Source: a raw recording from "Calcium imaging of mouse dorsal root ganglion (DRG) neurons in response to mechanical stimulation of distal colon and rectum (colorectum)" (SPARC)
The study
The authors image DRGs ex vivo, still connected to the colorectum, while applying distension, mucosal shear and then chemicals to it, to characterise colorectal sensory neurons and map their locations in thoracolumbar and lumbosacral ganglia.

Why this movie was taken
It is one of many recordings, here the T12 ganglion of a female mouse (15.5 weeks, saline group). The file name indicates mucosal shear, fluid flow along the colorectal lining (20-30 ml/min in the protocol). VGLUT2 sensory neurons express GCaMP6f, brighter when calcium rises. Only a small share of a ganglion's neurons serve the colon. Top: widefield fluorescence, reduced in size. Bottom: same field, aligned, showing each spot's rise over baseline relative to its surroundings (black none, white 6%), lightly smoothed; it hides field-wide changes, and movement, focus shifts, debris or dust can light it up. 175 frames cover 0 to 34.8 s, one kept in 12 of 2100, so brief events may be missed. Stimulus onset and scale are not recorded; the record's pixel size and frame rate do not fit this file. The recording was not chosen for its content and may be uneventful.

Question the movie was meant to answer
Do any neurons in this ganglion change calcium during colorectal mucosal shear, and if so which, when and for how long?

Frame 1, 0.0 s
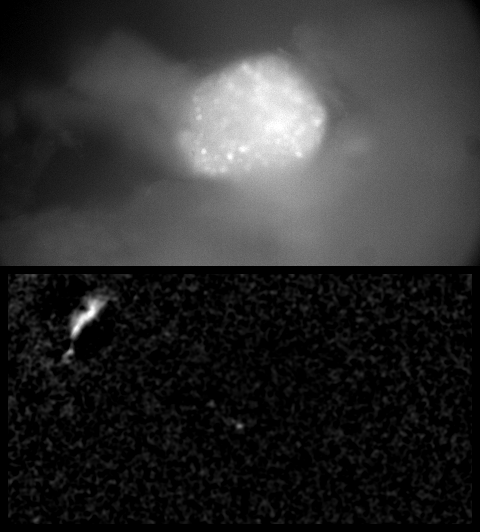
This T12 ganglion holds the cell bodies of sensory neurons, each with one axon that splits into a branch to the periphery and a branch to the spinal cord. Only a few serve the colon. In those, fluid shear along the mucosa would probably open mechanically gated channels in the endings, either directly or through signals from the epithelium. Spikes would then travel to the ganglion and open voltage-gated calcium channels in the soma, and GCaMP6f would brighten. In lumbosacral ganglia, GCaMP6f transients in the soma resolved single spikes at up to about 4 Hz; faster firing fused into a raised plateau (PMC6513768).

The ganglion now looks largely quiet. Its packed VGLUT2 neurons glow diffusely, with brighter somata along the lower margin. That standing brightness may reflect more indicator, higher resting calcium, a shallower position or poor health, so it does not identify colonic afferents. One small, weak rise lies near the bright somata at the lower margin, a candidate for slightly raised calcium in one neuron, but a single frame cannot separate it from noise or a slight shift. The strongest signal is an elongated streak outside the ganglion, along the edge of the dim adjoining tissue, perhaps nerve or connective tissue. Its shape and place suggest tissue movement rather than a neuronal response. Whether shear has begun is unknown.

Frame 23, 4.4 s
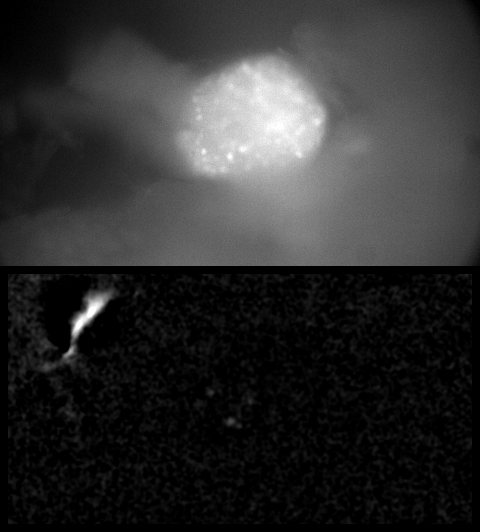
One neuron near the lower margin probably fires in repeated, separate events, either single spikes or very short bursts. Its GCaMP6f signal jumps by about 2-3% of the soma's brightness near 0.8, 1.8, 3.0 and 3.6 s and sags after each jump, the fast rise and slower decay expected when calcium enters briefly and is then cleared. At about one event per second, calcium does not return fully to rest between them.

A neighbouring neuron, one of the standing-bright somata, behaves differently: already faintly raised at 0.2-0.4 s, it sags by 1.2 s, then climbs over about a second to a higher level by 2.4 s and holds most of it. This suits repeated firing too fast to resolve. The two follow separate courses, and the other bright somata do not light up, so a shift of the ganglion explains them poorly. A fainter spot on the side facing the adjoining tissue emerges at 4.0-4.4 s. Most of the ganglion's neurons stay quiet.

Outside the ganglion, the streak strengthens by 0.8 s and then holds its place along the tissue edge, which still suggests displaced tissue or debris rather than neuronal calcium. Nothing here marks the start of shear.

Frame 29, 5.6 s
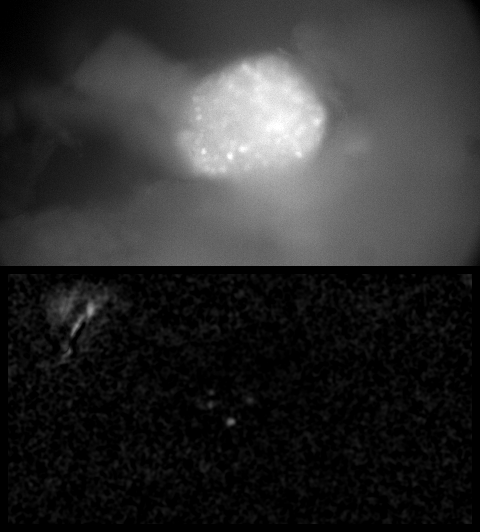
The two lower-margin neurons now part company. The standing-bright one raises its calcium further, to a maximum at 5.0-5.2 s, probably as its firing quickens. Its neighbour makes no new jump after about 3.6 s and decays to background by about 5 s, as expected once firing stops and calcium is cleared. These are two cells, one still active and one silent, rather than one.

On the side of the ganglion facing the adjoining tissue, two more neurons become candidates. The upper one holds a weak, fairly steady signal. The lower one jumps from background to clearly visible between 5.2 and 5.4 s, fast enough for a single spike or short burst. A third, fainter spot in mid-ganglion hovers just above background.

Between 5.4 and 5.6 s the tissue outside the ganglion moves abruptly. Its blurred edge sharpens, and the streak and its dark flank largely collapse together, which fits an edge returning toward its baseline position far better than calcium decay. The lower cell's jump comes just before this jolt, and no other soma steps with it, so the jolt probably did not create it. Whether contraction, fluid flow or handling moved the tissue is unknown; it cannot be taken as shear onset.

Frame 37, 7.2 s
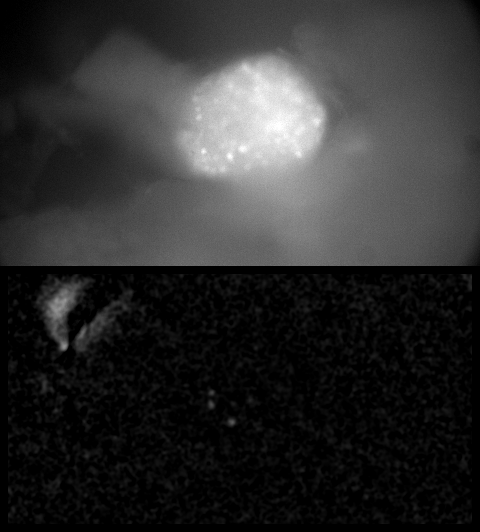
The lower of two neighbouring neurons on the side facing the moving tissue probably fires a second discrete event. Its calcium decays from 5.6 s to near background at 6.4 s, then jumps to a higher peak at 7.0 s, within a few tenths of a second. That rise and fall is what GCaMP6f shows for one spike or a brief burst. The upper neighbour does not share the jump; it climbs slowly and modestly across the same interval, so the two cells follow separate courses.

The standing-bright neuron near the lower margin keeps its signal, dimmer by 7.2 s, while the faint mid-ganglion spot fades slightly.

The tissue outside moves back and forth: its edge signal is displaced one way at 6.2-6.6 s, passes through an intermediate state at 7.0 s, and has bright and dark flanks rearranged by 7.2 s. The earlier jolt was therefore probably one phase of a repeated movement, perhaps from flow or contraction. The lower cell brightens as the tissue shifts back, so motion needs considering, but the ganglion itself moves by well under a tenth of a soma's width and the adjacent cell does not jump with it.

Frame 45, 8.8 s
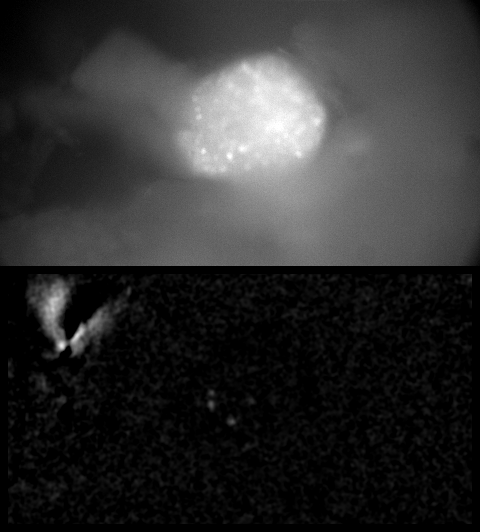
The lower of the paired neurons facing the moving tissue probably fires a third discrete event. Its calcium falls to background by 8.0 s, then jumps back from 8.2 to 8.6 s to about the height of the last peak. Successive events now lie about 1.6 s apart, so the cell is probably firing slowly and rhythmically, clearing most of its calcium between events. Its upper neighbour shows no such gap: its signal rises to about 7.8 s and stays visible, as sustained low-rate firing would make it.

The standing-bright lower-margin neuron keeps its calcium raised, with a second maximum near 8.0 s just as the lower cell of the pair is lost, then begins to fall. Three neurons on three time courses point to independent activity rather than one shared shift.

The tissue outside moves farther from baseline by 7.4 s and then stays displaced, its edge signal strengthening by 8.8 s. It makes no movement that matches the lower cell's loss and return, so the two are probably not linked. Shear onset remains unidentified.

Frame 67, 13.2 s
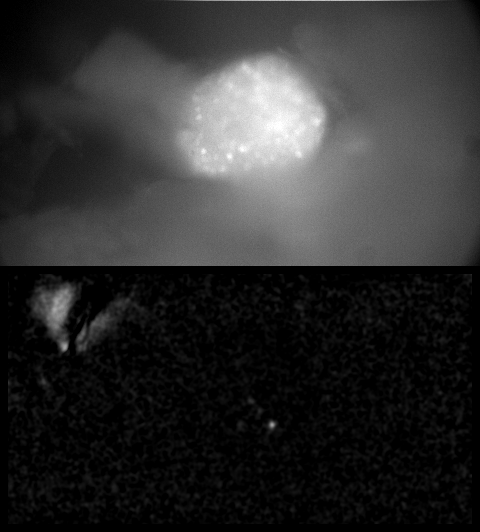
A different neuron farther along the ganglion's lower margin now gives the strongest calcium response so far. Rising from about 9.0 s, its compact signal builds to a peak near 12.4 s and stays high to 13.2 s. A ramp lasting about 3 s is slower than GCaMP6f needs to report one burst, so the cell is probably firing repeatedly, with calcium entering faster than it is cleared. Whether it serves the colon, or shear drives it, is unknown.

The earlier cells fall silent on separate schedules. The standing-bright lower-margin neuron declines steadily from 8.2 s and is gone by about 12 s. Of the pair facing the moving tissue, the upper cell fades from about 10 s, while the lower one fires once more, jumping at 10.2-10.6 s and then decaying for over a second. A late jump in one cell while its neighbours fade is hard to explain by refocusing.

The outside tissue makes brief excursions between about 9.2 and 9.8 s, early in the ramp, but holds nearly still while most of the new signal grows. It then shifts partway back by 13.2 s without erasing it, so that movement probably did not cause the rise.

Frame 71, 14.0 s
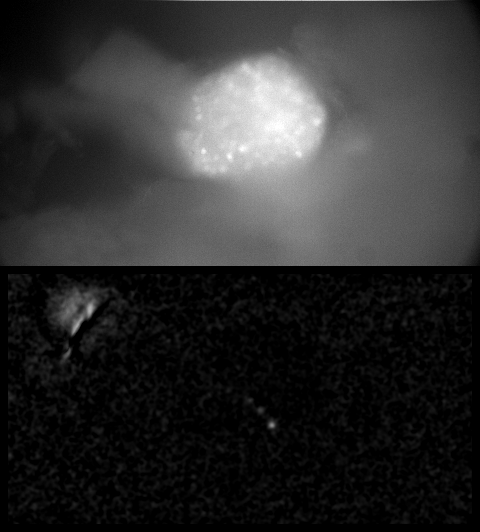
The lower-margin neuron probably still holds raised calcium, now just past its peak: its compact signal stays the strongest in the ganglion but dims slightly from 13.2 to 14.0 s. Firing that slows rather than stops could do this, as could slow calcium clearance from a large soma. A second, smaller rise is now more believable just deeper in the ganglion. It belongs to a neuron not active before, well away from the earlier pair, and strengthens from barely visible at 13.2 s to a distinct spot by 13.8-14.0 s. One neuron declining as its neighbour rises could mean separate firing.

The outside tissue keeps moving over the same interval, its edge pattern shifting steadily and one broad flank fading, but the ganglion itself hardly moves. The standing-bright somata do not light up either, which argues against a whole-ganglion shift. Neither cell can be tied to shear, whose onset remains unknown.

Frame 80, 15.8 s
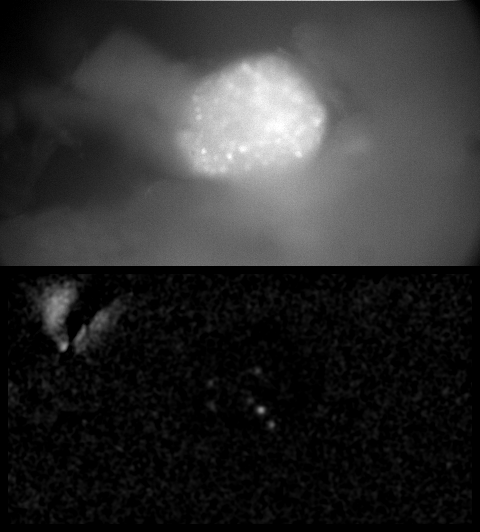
Activity is passing from one neuron to another, and a few more join. The deeper neighbour of the lower-margin cell keeps brightening, matches it by about 14.8 s and is the strongest spot from 15.0 s, while the lower-margin cell slowly fades. Their opposite courses over nearly 2 s suit two neurons with separate firing, one building calcium as the other clears it.

The intermittently firing neuron on the side facing the moving tissue also fires again: its calcium jumps from background between 15.0 and 15.4 s and is falling by 15.6 s, a brief event like its earlier ones. A central neuron rises more gradually from about 14.4 s and lasts through 15.8 s, making it a plausible further cell. The uppermost of three spots facing the moving tissue rises slightly. Recruitment by shear is possible but unproven.

The outside tissue jumps between 14.0 and 14.4 s and again between 15.6 and 15.8 s, but shifts little while these signals develop. The brief event at 15.0-15.4 s falls between the two jumps, which weakens motion as its cause.

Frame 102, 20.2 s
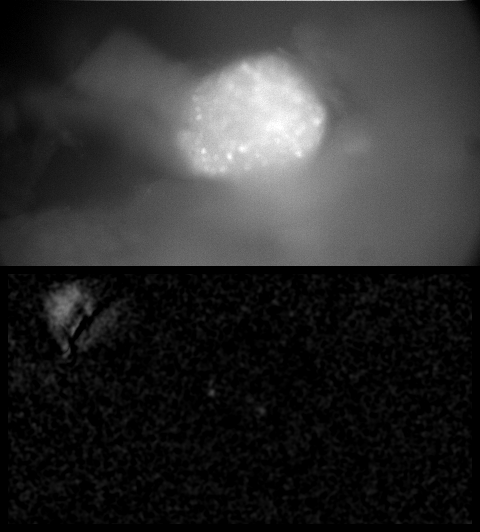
The ganglion's most active neurons are probably returning toward resting calcium, their firing slowing or stopping while pumps and exchangers clear what entered. The deeper cell peaks at about 16.4 s, stays strongest through 17.2 s, then declines over several seconds and at 20.2 s still holds about a third of its peak. So slow a fall is longer than GCaMP6f decay alone would give, so some firing probably continues. Its lower-margin neighbour is nearly gone by 18.0 s, after about 9 s, and the central candidate fades too.

On the side facing the moving tissue, the intermittently firing neuron produces two more discrete events, peaking near 17.6 and 19.0 s, each rising within about half a second and decaying over the next second. By 20.2 s it is quiet, and the spot just beside it that now stands out is its upper neighbour, a separate cell beginning a slower rise.

The outside tissue swings outward by 16.6 s, back by 17.2-18.0 s, out again by 18.8 s and back by 20.2 s. The deeper cell's steady fade does not follow these swings. The two brief events fall on opposite phases of the swing, so movement is an unlikely cause. Nothing marks when shear started or stopped.

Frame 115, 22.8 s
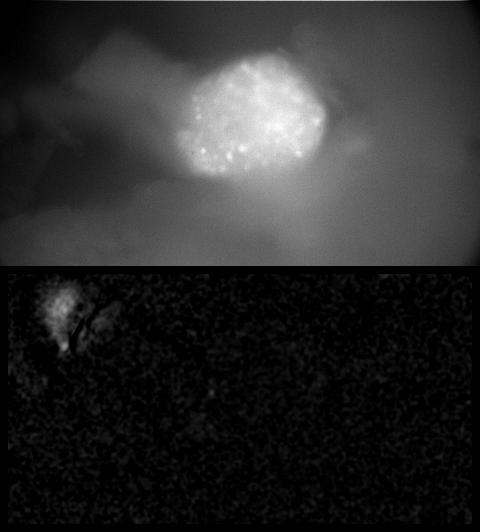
The ganglion's neurons return almost to rest, each on its own schedule. The deeper cell finishes its long decline, reaching background by about 22.4 s. The upper neuron facing the moving tissue peaks at 20.4 s, then falls to a weak signal by 21.4 s and almost to background by 22.2 s. The lower-margin neuron that fired repeatedly at the start of the recording gives one small, brief rise at 20.6 s and is quiet by about 21.4 s. Because one cell is ending a slow decay, one a modest rise and one a brief event, their joint silence near 22 s does not need a shared cause.

The outside tissue shifts between 21.0 and 21.6 s, then moves back by 22.4 s, without a step in these cells. From 22.4 to 22.8 s the whole field darkens, inside and outside the ganglion, by similar absolute amounts. That points to a change in stray or scattered light rather than calcium. A faint haze appears near the lower margin as this happens, where the ganglion loses proportionally less than its dim surroundings, so the haze is not firing. The upper neuron facing the tissue may be reappearing at 22.8 s. No response can be tied to shear.

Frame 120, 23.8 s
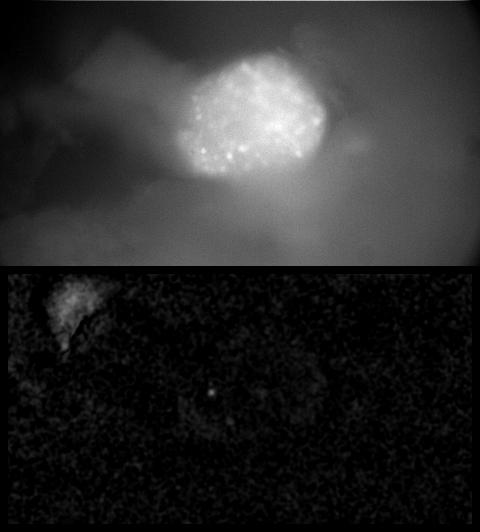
One neuron on the ganglion's side facing the moving tissue probably raises its calcium again, the upper of the pair seen there earlier. Barely visible at 22.8 s, its compact signal grows through 23.0 and 23.2 s, stands out by 23.4 s and holds to 23.8 s. A climb over about half a second followed by a plateau fits a short run of spikes, with calcium entry then roughly balancing clearance. The cell does not coincide with a standing-bright soma, so a slight shift of a bright cell is a weak explanation.

Two other neurons begin to rise in the same second: the standing-bright lower-margin soma from about 23.2 s, and a broad mid-ganglion signal, still faint. Three cells starting together could reflect a shared drive, perhaps the stimulus or handling, or coincidence.

Their start follows the darkening of the whole field, which continues in steps to 23.6 s. The haze along parts of the ganglion's margin grows with it, so that haze is an effect of the lost background light rather than of many neurons firing. The darkening cannot make compact spots in three cells while other bright somata stay unchanged. The outside tissue moves back and forth meanwhile. A link to shear remains a guess.

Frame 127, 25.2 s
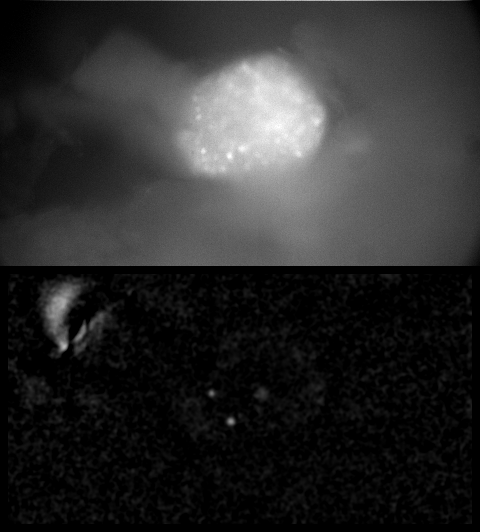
The standing-bright neuron near the ganglion's lower margin probably builds calcium over nearly 2 s, consistent with repeated firing rather than one brief burst. Its compact signal, weak at 23.8 s, is distinct by 24.4 s, overtakes the neuron facing the moving tissue by about 24.8 s and peaks near 25.0 s. It is the same soma that was active through the first 10 s, so this neuron appears to fire in long episodes. A small shift of a bright cell remains possible in principle, but the other bright somata stay dark.

The neuron facing the tissue gains a little more calcium to 24.4-24.6 s, then dims slightly, perhaps as its firing slows. The broader mid-ganglion rise keeps growing and is plain by 24.8-25.2 s, possibly a large or deeper, defocused neuron.

The field stays dark but steady from about 24 s, and so does the haze along the margin, while all three cells keep changing in their own ways; the darkening therefore does not set their time courses. The outside tissue shifts mainly by 24.2 s, then changes little as the lower-margin signal keeps growing, which argues against that movement as its cause. None of these signals can be tied to shear.

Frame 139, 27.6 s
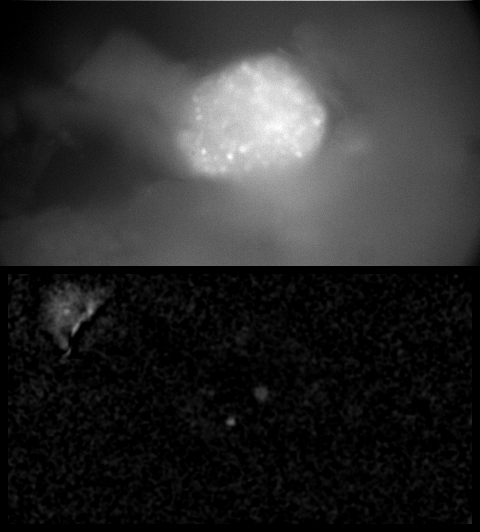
One mid-ganglion neuron probably gains calcium slowly while another clears it. The mid-ganglion signal, faint and broad at 25.2 s, persists and becomes more distinct by 27.2-27.6 s, so sustained low-rate firing is plausible. Its breadth suggests a large or defocused soma. The neuron facing the moving tissue falls to about a third of its peak by 26.8 s, then stays there at the edge of detection, as if firing had slowed and not fully stopped. The lower-margin neuron holds its calcium but dims modestly, perhaps as its firing slows.

The haze along the ganglion's margin is strongest around 26.0-26.4 s, when the whole field darkens a little more, and weakens by 26.8 s as the field partly recovers. It therefore follows background light, and the neurons do not follow it.

The outside tissue moves abruptly between 27.2 and 27.6 s, and the ganglion makes its own largest shift of the recording so far, still only a few percent of a soma's width. Neither remaining neuron jumps with it, which is a useful test: movement of this size does not produce or erase these signals. None of these changes identifies shear onset or offset.

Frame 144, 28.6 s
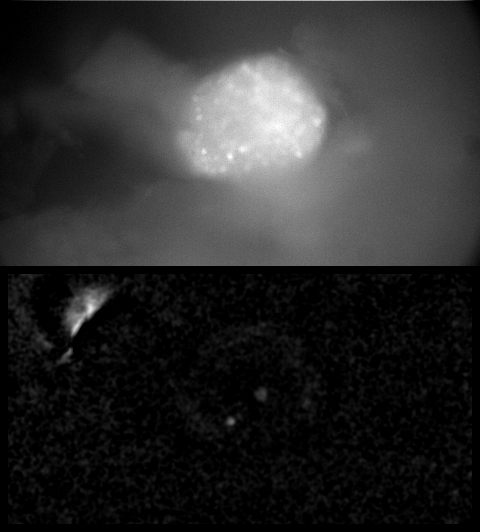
Two neurons probably keep their calcium raised, the lower-margin cell now for about 5 s and the mid-ganglion cell for slightly longer. GCaMP6f would usually decay noticeably over that time after a single burst, so repeated low-rate firing, with calcium entry nearly matching clearance, remains the likelier cellular explanation. The mid-ganglion signal no longer builds and looks slightly weaker by 28.6 s, perhaps as firing slows.

The upper neuron on the side facing the moving tissue shows a small bump at 27.8-28.0 s and sinks toward background by 28.4 s. It sits exactly where that cell was active before, so a few late spikes are plausible, though the signal is weak. The haze along the ganglion's margin returns as the field darkens slightly again, so it says nothing about focus or firing.

The outside tissue jumps again between 27.6 and 27.8 s, then drifts, its edge signal strengthening. Both sustained neurons pass through the jump almost unchanged, which argues against that movement as their cause. Shear still cannot be linked to either.

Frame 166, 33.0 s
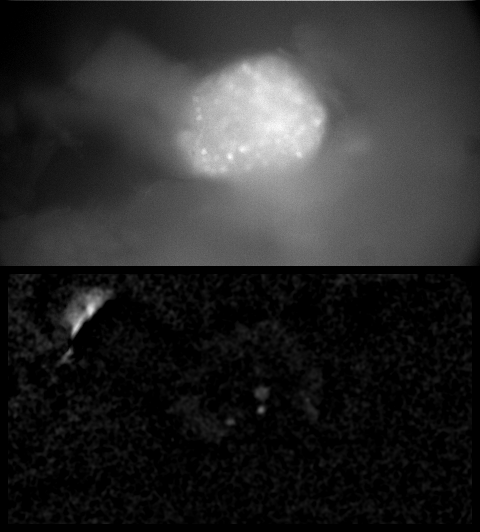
A second mid-ganglion neuron starts to gain calcium again beside one that is already active. Just toward the lower margin from the sustained cell, a compact spot jumps up at 31.4-31.8 s and builds to a distinct signal by 33.0 s. Its position is that of the deeper cell active from about 13 to 22 s, so the same neuron probably begins a second episode of repeated firing. The sustained neuron has kept its calcium raised for about 9 s and is slightly stronger from 31 s. A fainter neuron just beyond it also rises from about 30.4 s.

On the side facing the moving tissue, the intermittently firing cell gives one more brief event, rising from 29.4 to 30.0 s and gone by about 31 s, while its upper neighbour fades for good after a small bump at 29.4 s.

The standing-bright lower-margin neuron dims to under half its earlier level at 31.0 s, then partly recovers by 32.6 s, as slowed and then renewed firing could do. The whole field darkens again from 31.8 to 32.4 s, and the marginal haze returns with it, but the second neuron starts first and the sustained one does not react. Nothing links these cells to shear.

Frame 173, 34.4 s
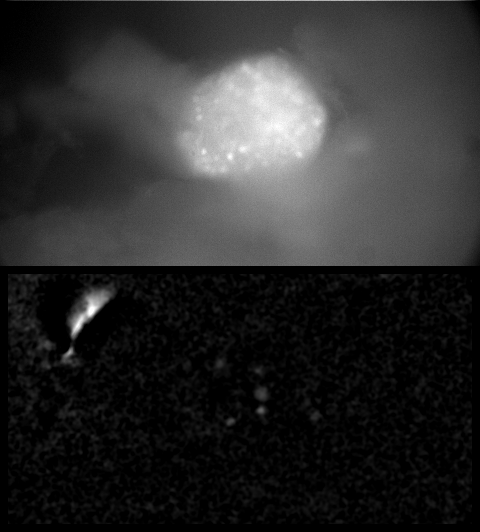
The mid-ganglion pair probably keeps firing at a low rate: the sustained neuron has now held raised calcium for over 10 s, and its renewed neighbour stays compact and strong beside it. Both stay level while the field brightens again from 34.0 s and the haze along the ganglion's margin disappears, so neither depends on that change of light. The lower-margin neuron dips at 33.8 s and recovers by 34.2 s, before settling a little lower, more like intermittent firing than a change of light.

A spot just beyond the pair, already present at 33.0 s, grows clearer by 34.4 s. On the side facing the moving tissue a new spot appears at 33.6 s and peaks at 34.2 s, a rise of about half a second that suits a brief event in one neuron. On the opposite side a broader signal has been growing since about 32.8 s; it lies within the marginal haze, so it is the least certain. These rises start at different times, which argues against one shared focus change.

The outside tissue shifts mainly before 33.6 s, with no matching jump in the pair. Several neurons are plausible responders, but none can be tied to shear.

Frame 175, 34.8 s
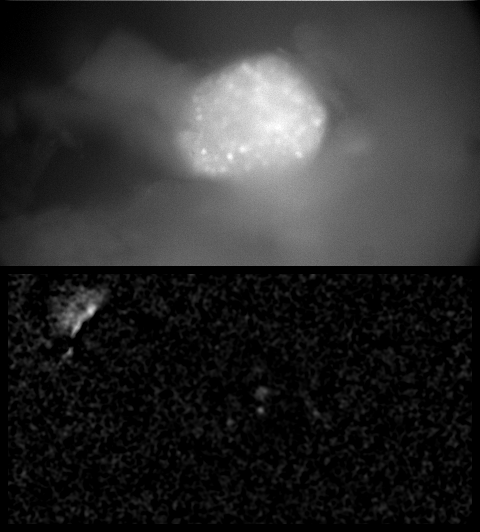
The mid-ganglion pair still holds modestly raised calcium as the recording ends, so both neurons are probably still firing at a low rate: the sustained cell for over 11 s, its neighbour for roughly 3 s in this second episode. The lower-margin neuron also remains raised, at less than half of its 25 s peak. The spot facing the moving tissue fades within about half a second, as a brief event would, while the one just beyond the pair dims and the one on the opposite side becomes an indistinct streak. The last frame is noisier, so its dimming may not all be calcium clearance.

The outside tissue shifts again, its dark flank largely filling in, without displacing the pair.

Overall, about seven neurons change calcium in two ways. Two give brief, repeated events with fast rises, consistent with single spikes or short bursts; the others mostly show slow rises lasting from about 3 to more than 11 s, consistent with sustained firing. Separate timing, and stability through shifts of the ganglion, make movement or refocusing a poor explanation for the clearest ones. Without a known onset none can be assigned to shear.

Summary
This ganglion holds VGLUT2 sensory neurons, a few of which serve the colon. Mucosal shear would be expected to trigger spikes in those endings. Spikes reaching the soma admit calcium, which GCaMP6f reports. Most neurons stayed quiet; about seven changed. Two fired in brief events with fast rises. One near the lower margin did so about once a second until 4 s, with small later events near 13 and 20.6 s. Another, facing the moving tissue, did so near 5.5, 7.0, 8.7, 10.6, 15.4, 17.6, 19.0 and 30.0 s. Such events of 2-4% suit single spikes or short bursts, which GCaMP6f can resolve in these somata (PMC6513768). The rest rose slowly. A standing-bright lower-margin cell was active until about 11 s and again from 23 s to the end. A second lower-margin cell rose from 9 s, peaked near 12.4-13 s and faded by about 18 s; its deeper neighbour was active from 13 to 22 s and again from 31.5 s. A cell beside the intermittent one was raised at 4-11, 19-21 and 22.6-27 s, and a broad mid-ganglion cell from about 23 s to the end. Sustained firing, with calcium entry nearly balancing clearance, is the likeliest explanation for these. Tissue movement does not match them. The haze along the ganglion's margin after 22.6 s follows a darkening of the whole field, not firing or focus.

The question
The movie answers this partly. About seven neurons probably changed calcium, two in events of about a second and five in episodes of roughly 2 to more than 11 s; two or three fainter ones are possible. Nothing shows that shear drove them: its onset is unrecorded and no neuron is identified as colonic. Three cells, at the lower margin, facing the tissue and in mid-ganglion, did start rising within about a second of each other at 22.6-23.4 s, just as the field darkened, so a shared trigger is possible but unproven. Other recordings of this ganglion argue against a shear-specific response: the intermittent cell's site fires similar brief events in two recordings that were probably distension and in three other shear recordings, and the standing-bright cell's site has slow rises in both of the former. Ongoing firing, or afferents sensitive to both stimuli, would explain this.

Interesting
1. The same somata become active repeatedly, within this movie and across recordings. The standing-bright cell at 8.8 s returns at 27.6 s, and the deeper cell of 13-22 s returns at 31.5 s. This suggests ongoing activity in a small set of neurons. Confidence: high for position and for the fast events being neuronal, low for cause. Test: record without stimulus, then with the colorectum disconnected, and block spikes with tetrodotoxin plus a blocker of resistant sodium channels.

2. Neighbouring neurons become active in turn: the lower-margin cell at 12-13 s, then its deeper neighbour at 16 s. In a probable distension recording at the same depth the order is reversed, the deeper cell first. Coupling through satellite glia or released transmitter is a guess; chance could suffice. Confidence: low. Test: gap-junction or purinergic blockers, with full-rate correlation analysis.

3. The adjoining tissue moves repeatedly, perhaps through muscle contraction, flow or handling, and the whole field darkens at 22.4-23.6 s. Confidence: high for both, low for cause. Test: record flow, light level and gut movement together, then add nifedipine to suppress contraction.

